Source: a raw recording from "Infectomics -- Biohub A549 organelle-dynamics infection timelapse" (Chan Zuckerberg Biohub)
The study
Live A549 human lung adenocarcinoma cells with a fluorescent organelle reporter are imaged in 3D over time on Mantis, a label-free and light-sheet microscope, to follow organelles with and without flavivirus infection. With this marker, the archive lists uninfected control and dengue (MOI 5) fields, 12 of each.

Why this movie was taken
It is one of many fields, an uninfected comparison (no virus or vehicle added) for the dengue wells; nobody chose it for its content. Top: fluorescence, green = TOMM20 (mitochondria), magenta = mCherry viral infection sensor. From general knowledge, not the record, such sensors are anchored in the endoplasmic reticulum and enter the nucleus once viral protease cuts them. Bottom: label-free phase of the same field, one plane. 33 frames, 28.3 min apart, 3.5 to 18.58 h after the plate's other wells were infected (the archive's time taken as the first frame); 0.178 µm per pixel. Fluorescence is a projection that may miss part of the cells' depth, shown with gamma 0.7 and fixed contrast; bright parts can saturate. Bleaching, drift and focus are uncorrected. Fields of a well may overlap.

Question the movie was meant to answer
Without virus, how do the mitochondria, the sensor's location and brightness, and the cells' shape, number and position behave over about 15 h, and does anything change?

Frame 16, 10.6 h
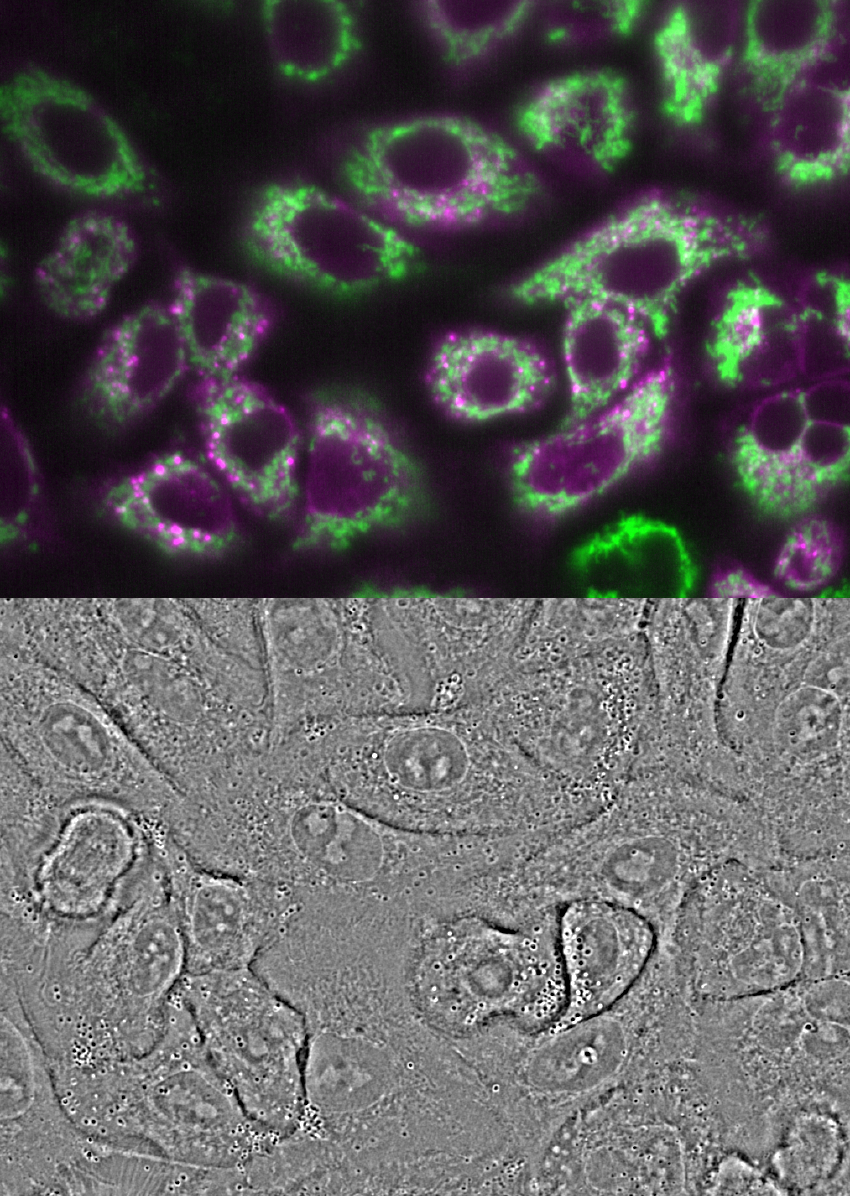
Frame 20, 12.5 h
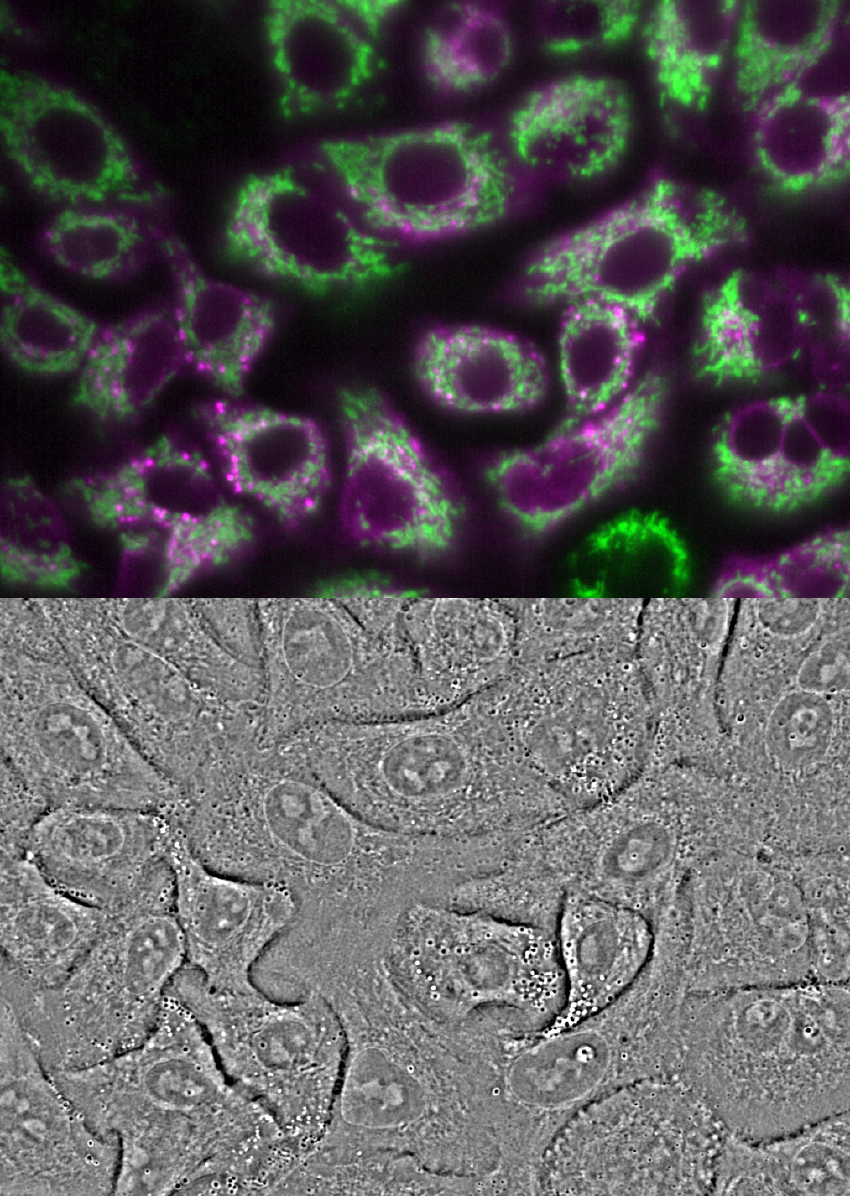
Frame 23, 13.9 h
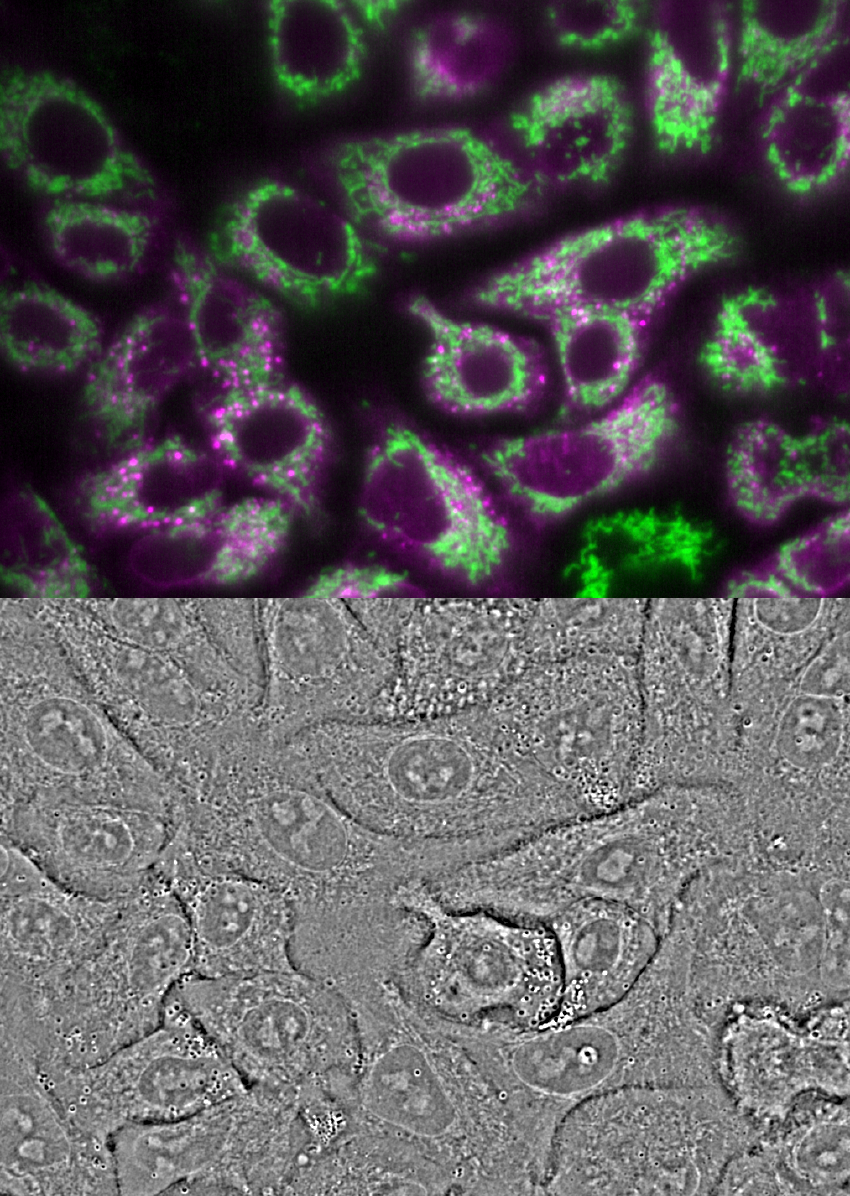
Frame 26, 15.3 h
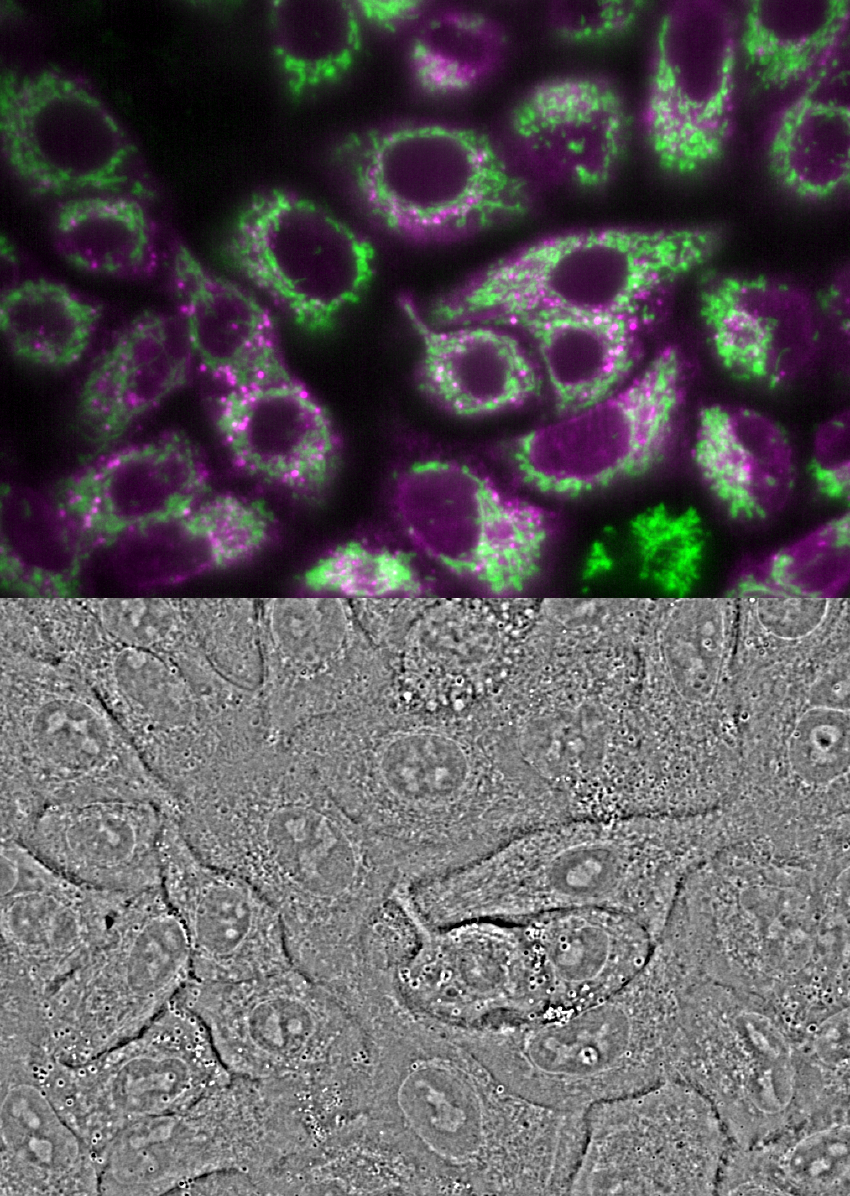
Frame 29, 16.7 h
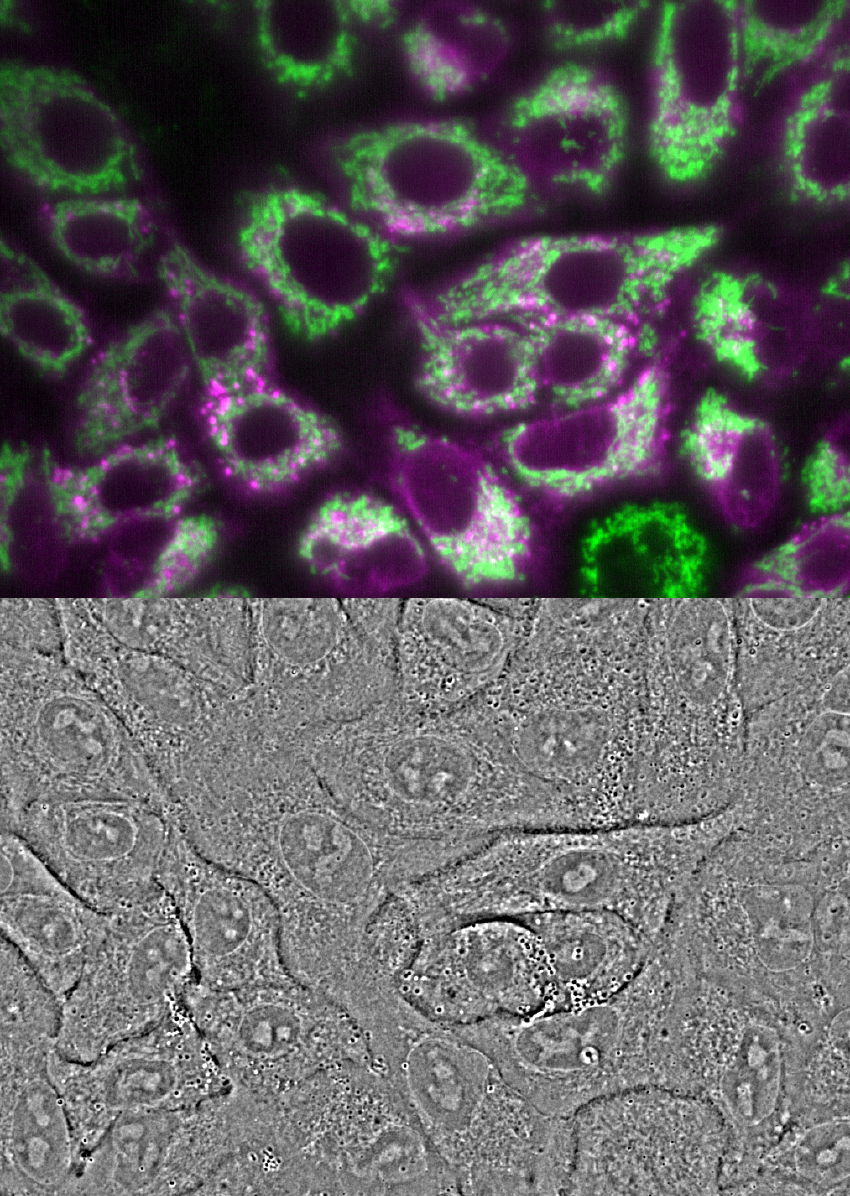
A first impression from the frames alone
A cell with several nuclear profiles loses all sensor rims together, divides, and re-forms a lobed or paired nucleus. Seen: two nuclear profiles, with a third at the field edge, are separated by thin sensor rims that meet in a Y. Nucleoli are gone by 13.4 h and all rims by 13.9 h. Two bodies are present at 14.3 h. The daughter in view has two dark nuclear areas with a bright sensor cluster between them, then a waisted nucleus or two touching nuclei. Established: cells with two nuclei can enter mitosis, and clustered centrosomes can give a bipolar division. Inference: the profiles share one cytoplasm and broke down synchronously, and uneven envelope re-formation carried the lobing into the daughter. If so, abnormal nuclear shape is inherited through a division that outwardly looks normal.

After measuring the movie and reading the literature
A three-nucleus cancer cell divides in two
One uninfected lung cancer cell with three nuclear outlines lost all of them within half an hour and split in two; the daughter in view looked pinched for about an hour and then showed one oval outline, so inheritance of an abnormal nuclear shape is not shown.

What could not be tested comes first: there is no 3D stack, DNA, lamin or centrosome label here, and the second daughter is mostly out of view. Connectivity, ploidy and mechanism are therefore inference.

The event itself is clear, once. In an uninfected A549 field, a cell at the right edge has two nuclear outlines pressed together from the first frame; a third moves alongside, and by frame 10 the three meet in a Y of thin ER-sensor rims, with mitochondria around the group and no cell border between them. The outlines are smooth, about 48, 30 and at least 46 µm2 in frame 21. Nucleoli fade at frames 21-22; all rims are present in 22 and absent in 23, when the cell is already a dumbbell; two bodies are present in 24. Grey levels are steady, and phase, which is not a projection, shows the rounding and division, so exposure or projection did not make the event. Projection could, however, merge or hide lobes.

The claim that abnormal shape was inherited is weaker. At frame 24 both daughters have two dark areas with bright sensor between or beside them. Yet 2 of 3 mononucleate divisions that I examined do this too (mothers), and the third gives C-shaped nuclei flanked by sensor. I infer that this is a telophase chromosome plate curved around its pole. In our daughter the nucleus is waisted in phase for three frames (25-27) and then one oval outline at 28-33. Against this reading, the sensor shows only part of that oval as clearly dark, so a second lobe at another depth remains possible. One control daughter also stays two-part or notched for four frames, so the waist cannot be called unusually long.

Of three bi- or multinucleate cells followed in two fields of one well, two divided. The second, with one large and one small nucleus, divides at frames 8-10 of field B_4_002001; its daughters each show one outline by frames 25-33, one of them notched at 25 in fluorescence. The third stays binucleate throughout. Dengue fields and the second control well were not tested. This is too few for a rate.

Two-way division of binucleate cells is documented by live tracking after blocked cytokinesis (PMC11287020) and in polyploid cancer cells (PMC6721694); polynucleate A549 cultures resume division after drug removal (PMC6199859). The archive record has no paper and does not mention it. I score this as a well-seen example of a known event, with the inheritance claim unsupported.

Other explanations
1) Inherited lobing (first reader), 15%. For: waist at 25-27; uneven sensor darkness at 27-33. Against: one smooth phase outline at 28-33; the same look after mononucleate divisions.
2) Two touching daughter nuclei persisting at different depths, 12%. For: two nucleoli, uneven sensor darkness. Against: one continuous phase outline, no dividing rim.
3) Separate cells dividing together, 3%. Against: no border between profiles; one dumbbell, two bodies.
4) One deeply lobed mother nucleus instead of separate nuclei, 15% (a question separate from 1 and 2). For: no 3D stack. Against: complete rims, solidity 0.96-0.98, profiles change relative position.
5) Focus, exposure or projection artefact for the rim loss, <2%. Against: steady grey levels, with rounding and division in the same frame in phase.

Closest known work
Nearest: PMC11287020 (opened by passages): live imaging of binucleate cells made by blocking cytokinesis, scored for bipolar or multipolar next mitosis; bipolar in a high proportion in some lines. Same: binucleate cell making a two-way division. Differs: drug-induced, H2B label, no envelope rim, no A549 in the passages returned.
PMC6721694 (opened by passages): polyploid MGC-803 and MCF-7 cells, heat-induced and control, tracked through bipolar or multipolar division. Differs: other lines, no envelope marker.
PMC6199859 (opened by passages): staurosporine-made polynucleate A549 cells resume division after drug removal; no significant polynucleate giant fraction untreated. Same line; differs in drug, and no single mitosis followed by envelope.
PMC12669695 (opening only, a check, not opened): Aurora A loss bends chromosome sets around poles at mitotic exit. Left as new: only an untreated A549 example with the envelope rims visible, which is not a new phenomenon.

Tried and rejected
Phase template matching for field overlap failed its own control (0.17-0.19 between consecutive frames). On blurred fluorescence, same-field controls gave 0.77-0.93 with one at 0.42, other fields 0.38-0.73: no overlap found, small edge overlap not excluded. Hole segmentation works on interphase nuclei but picks up background after division, so it was not used to count daughter nuclei after frame 24. My first draft said the waist outlasts normal divisions; dropped, because one control daughter still looks two-part or notched 4 frames after division.

